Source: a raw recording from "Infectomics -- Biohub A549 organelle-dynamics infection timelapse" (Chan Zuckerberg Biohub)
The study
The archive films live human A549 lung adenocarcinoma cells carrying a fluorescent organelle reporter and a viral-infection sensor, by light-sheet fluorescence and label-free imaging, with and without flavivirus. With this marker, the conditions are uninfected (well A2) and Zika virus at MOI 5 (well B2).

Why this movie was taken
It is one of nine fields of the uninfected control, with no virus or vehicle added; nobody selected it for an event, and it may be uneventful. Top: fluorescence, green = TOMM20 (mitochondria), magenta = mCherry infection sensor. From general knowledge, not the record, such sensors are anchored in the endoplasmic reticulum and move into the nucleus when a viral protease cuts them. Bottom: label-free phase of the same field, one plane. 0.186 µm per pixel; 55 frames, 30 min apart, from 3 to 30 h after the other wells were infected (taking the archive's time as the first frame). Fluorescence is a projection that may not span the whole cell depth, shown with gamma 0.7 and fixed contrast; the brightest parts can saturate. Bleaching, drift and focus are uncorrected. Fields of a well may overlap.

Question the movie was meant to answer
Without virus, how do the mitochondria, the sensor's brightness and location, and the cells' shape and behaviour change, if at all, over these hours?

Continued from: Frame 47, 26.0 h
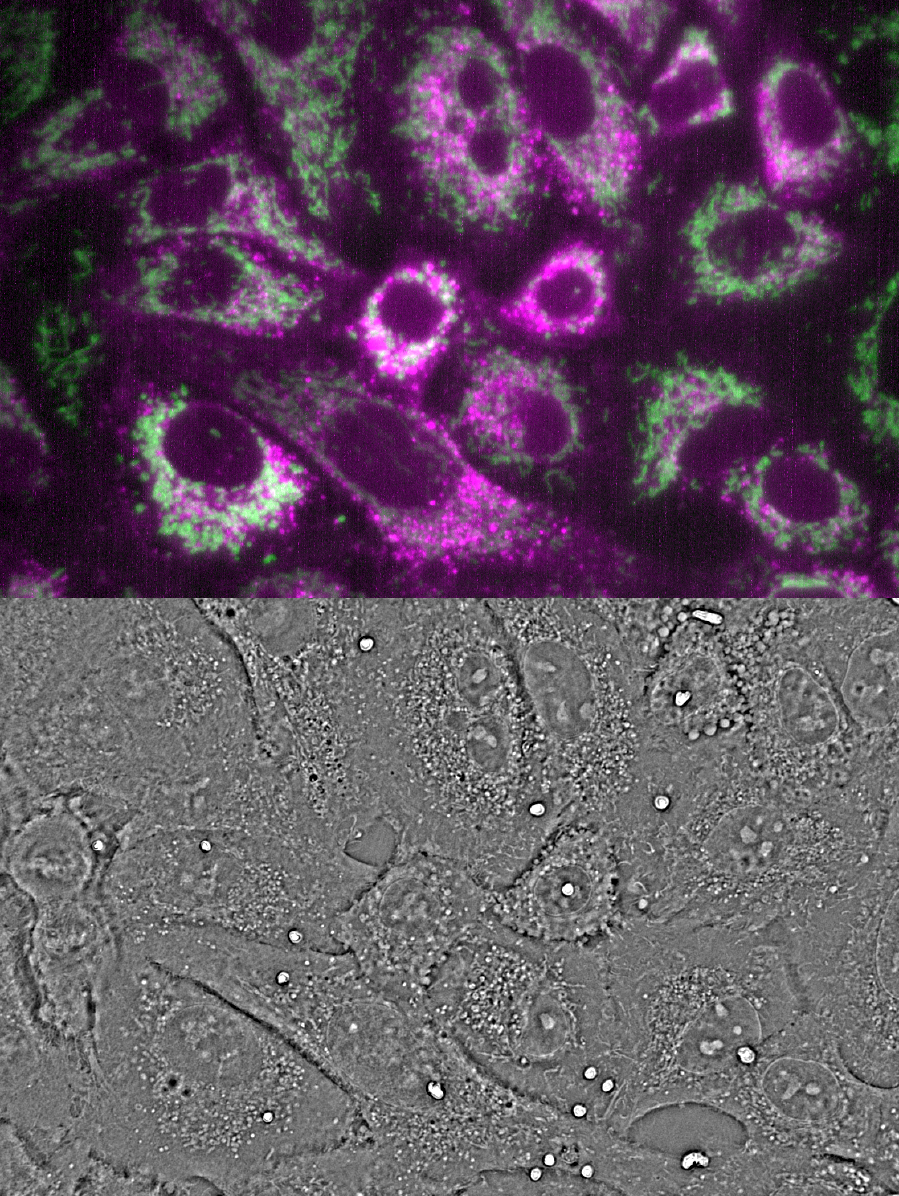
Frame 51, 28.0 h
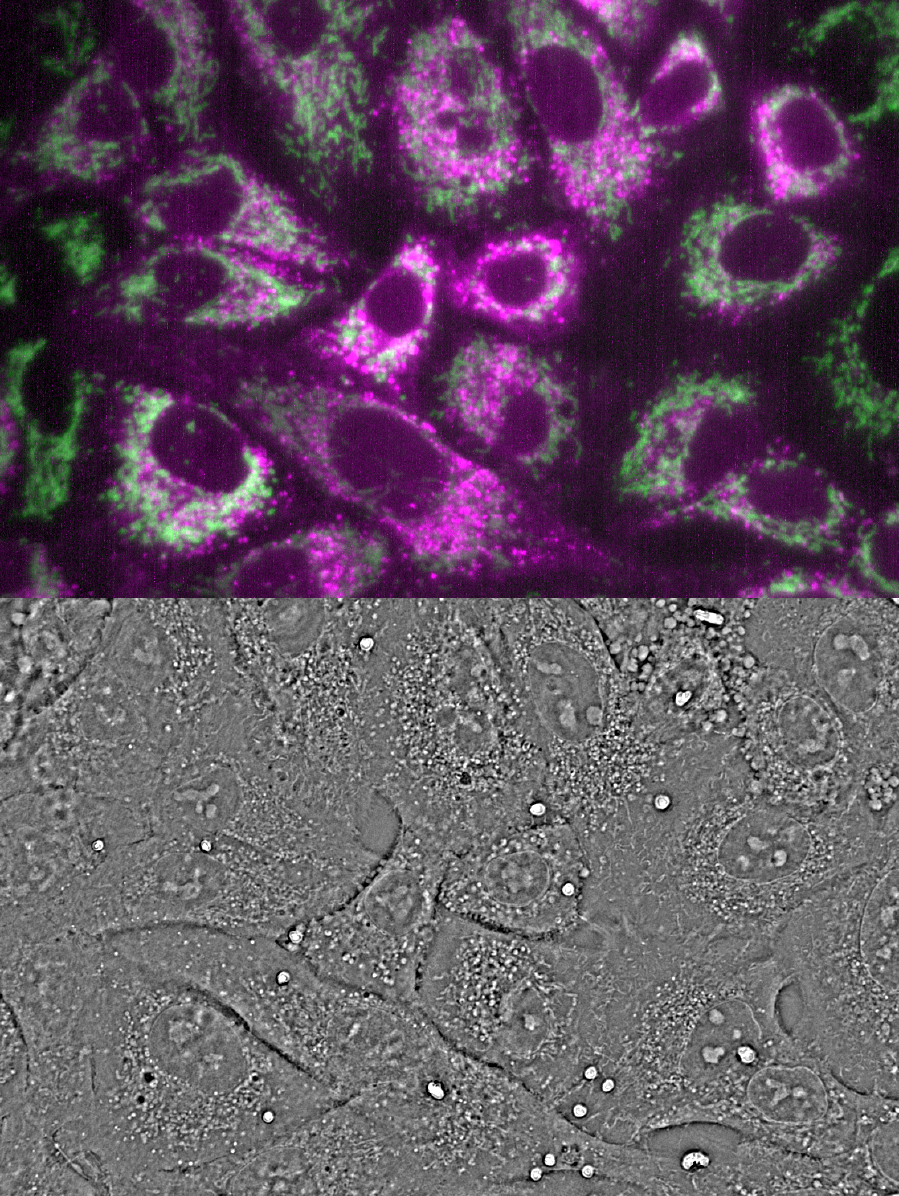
The far-left pair flattens within half an hour, which strengthens the division reading. By 26.5 h the beaded outlines are gone, and by 28 h two separate TOMM20 networks lie there, the lower one stretched around a dark nuclear area. The earlier sparse signal was therefore at least partly mitochondria outside the imaged depth, not lasting loss. Both cells show little mCherry.

The central daughters finally re-spread. The right one loses its beaded margin and extends toward its sister, while the left one lengthens, with mitochondria and puncta drawn toward both ends. Sharp, straight borders now separate them from neighbours, probably as their edges meet under tension.

In the upper-centre cell, mitochondria and puncta again cover the nuclear lobes by 28 h, while nearby nuclei stay clear, favouring local reshaping over defocus. In the large cell below the centre, threads over the nucleus become sparser, so that arrangement was temporary. No interphase nucleus clearly gains mCherry.

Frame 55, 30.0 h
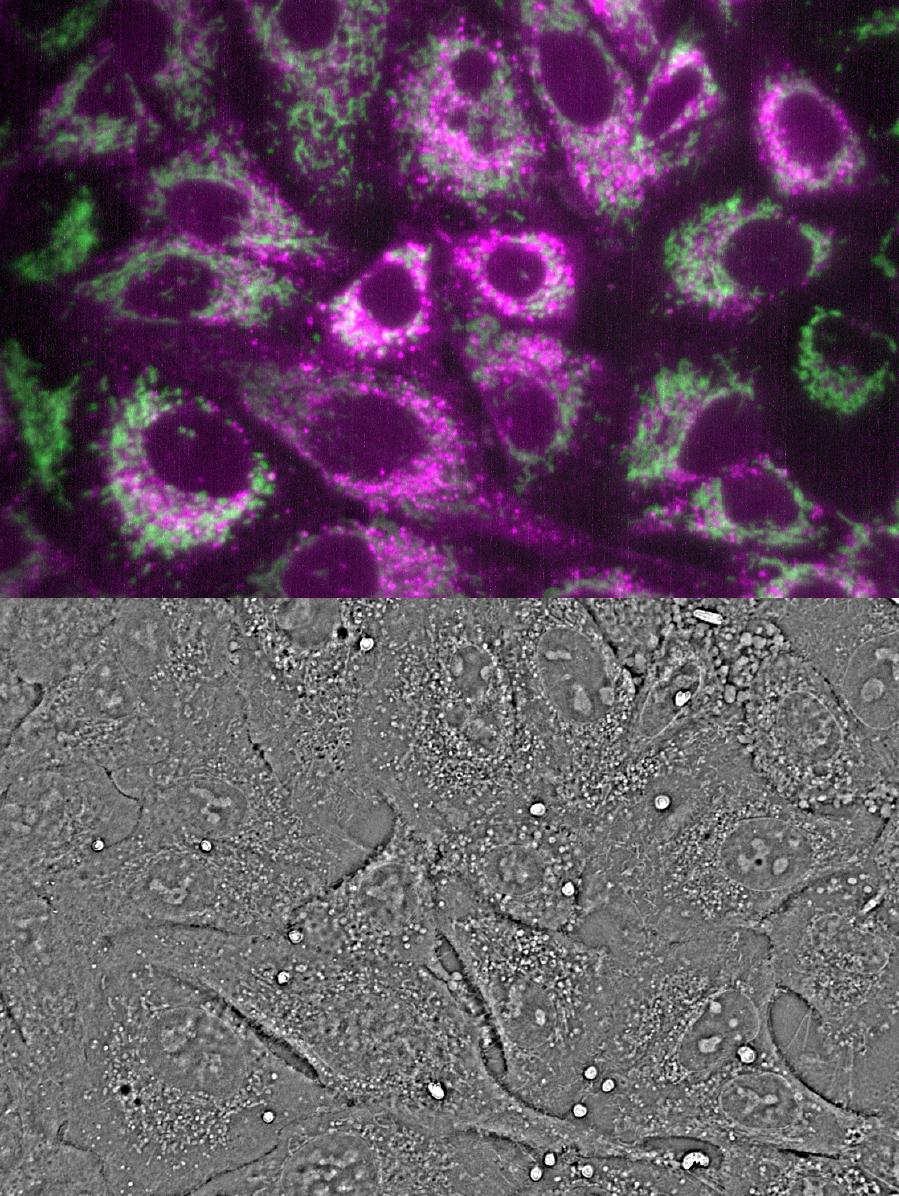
The uninfected culture is still dividing at 30 h. The cell at the right edge is spread at 28.5 h, although its mitochondria are already short rods. It pulls in its margin by 29 h, leaving retraction fibres, and at 29.5 h is a rounded body holding a cluster of radially arranged rods in phase, probably condensed chromosomes, with TOMM20-positive fragments outside them. By 30 h a flattened cell with a reforming nucleus lies there, its short mitochondria in an open ring. Its sister is not resolved at the edge, so completion of the division is inferred.

The large cell below the centre keeps remodelling: its puncta cluster disperses along the nuclear flank as a cleft opens beside its mCherry-rich neighbour, which elongates. Local contraction or weakened adhesion is likely. In the upper-centre cell, the nuclear lobes clear again, so their covering was reversible.

Over 27 h without virus, interphase mitochondria move and reshape but stay threadlike in most cells, fragmenting visibly around mitosis. Sensor levels differ between cells and puncta relocate; modest nuclear mCherry sometimes follows division, but no tracked interphase nucleus shows a sustained gain over its own cytoplasm.

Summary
These uninfected A549 cells form a motile, proliferating sheet. Actin-driven spreading probably closes the pocket at left by 7 h, but other gaps open and close to the end. TOMM20 shows mitochondria as mostly threadlike networks that shift between rings, caps and fans as cells change shape, probably by motor transport.

Ten divisions are well supported, at about 5, 11.5, 12, 13.5, 15, 16.5, two at 18, 21.5 and 26 h; four more, cut off by the field edge, are possible or likely near 16.5, 24, 26 and 30 h. In the clearest case, mitochondria are short scattered pieces at 14.5 h, are shared between two daughters by 15 h and form denser, more threadlike networks by 17 h. This fits the mitotic fission (PMC7998912) and later fusion known from other cells. Most daughters flatten within one to two hours, but the upper-right and central pairs keep beaded margins much longer.

mCherry puncta gather and disperse repeatedly, as endolysosomes could. Diffuse mCherry is stronger in cytoplasm than over nuclei, as expected of ER-retained sensor.

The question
Partly answered. Without virus, interphase mitochondria reshape but stay mainly threadlike (3.0, 12.5, 30.0 h); clear fragmentation accompanies mitosis (14.5 to 15 h). Cells migrate, contract reversibly and divide, and I saw no clear death. Sensor level varies between cells, but its location is stable: in the nuclei measured, mCherry is about 0.2 to 0.65 of the cytoplasmic level, highest in some daughters, and four interphase nuclei followed for 14 to 27 h end near their starting ratio. In a Zika field, two nuclei instead exceed their cytoplasm by 14.5 h and reach about 2 to 3.5 times it. Brightness is less certain. Field-average mCherry falls by a quarter to 15 h and ends about 40% above its start; TOMM20 halves by 15 h and ends about 20% below. Their shared falls near 7 and 11 h also occur in another control field and a Zika field, as does the rise after 23 h, most strongly in the controls, so focus or another imaging cause probably dominates. mCherry gains on TOMM20 in all three fields, through sensor accumulation, TOMM20 bleaching or both. Limited depth and cell turnover also prevent firm conclusions about slow mitochondrial change, and one field cannot represent the well.

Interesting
1. Two upper cells have lobed or multiple nuclei, with mitochondria in the clefts at 7.5 h. The upper-centre cell persists to 30 h without visible division. Failed cytokinesis or polyploid arrest could explain this. Confidence is high for divided-looking nuclei and low for cause; lamin and DNA staining with z-stacks, plus longer tracking, would test it.

2. mCherry puncta relocate reversibly and look more abundant late. Sensor may accumulate in lysosomes through ER turnover, or aggregate, but the field-wide brightening after 23 h would also make puncta easier to see. Confidence is high for movement and low for accumulation and identity. LysoTracker or LAMP1, bafilomycin and a sensor-free control would help.

3. Two sister pairs keep beaded margins for hours: the central daughters born at 18 h, the right one until about 28 h, and the upper-right daughters born at 13.5 h, still beaded at 30 h. Their mothers differed: the upper-right one was already beaded at 3 h, the central one was smooth and spread at 17 h. High sensor load, stress or crowding could slow re-spreading. The delay is clear, but its cause is a guess. Tracking many daughters against sensor level and local density, with annexin V and actin markers, would test it.

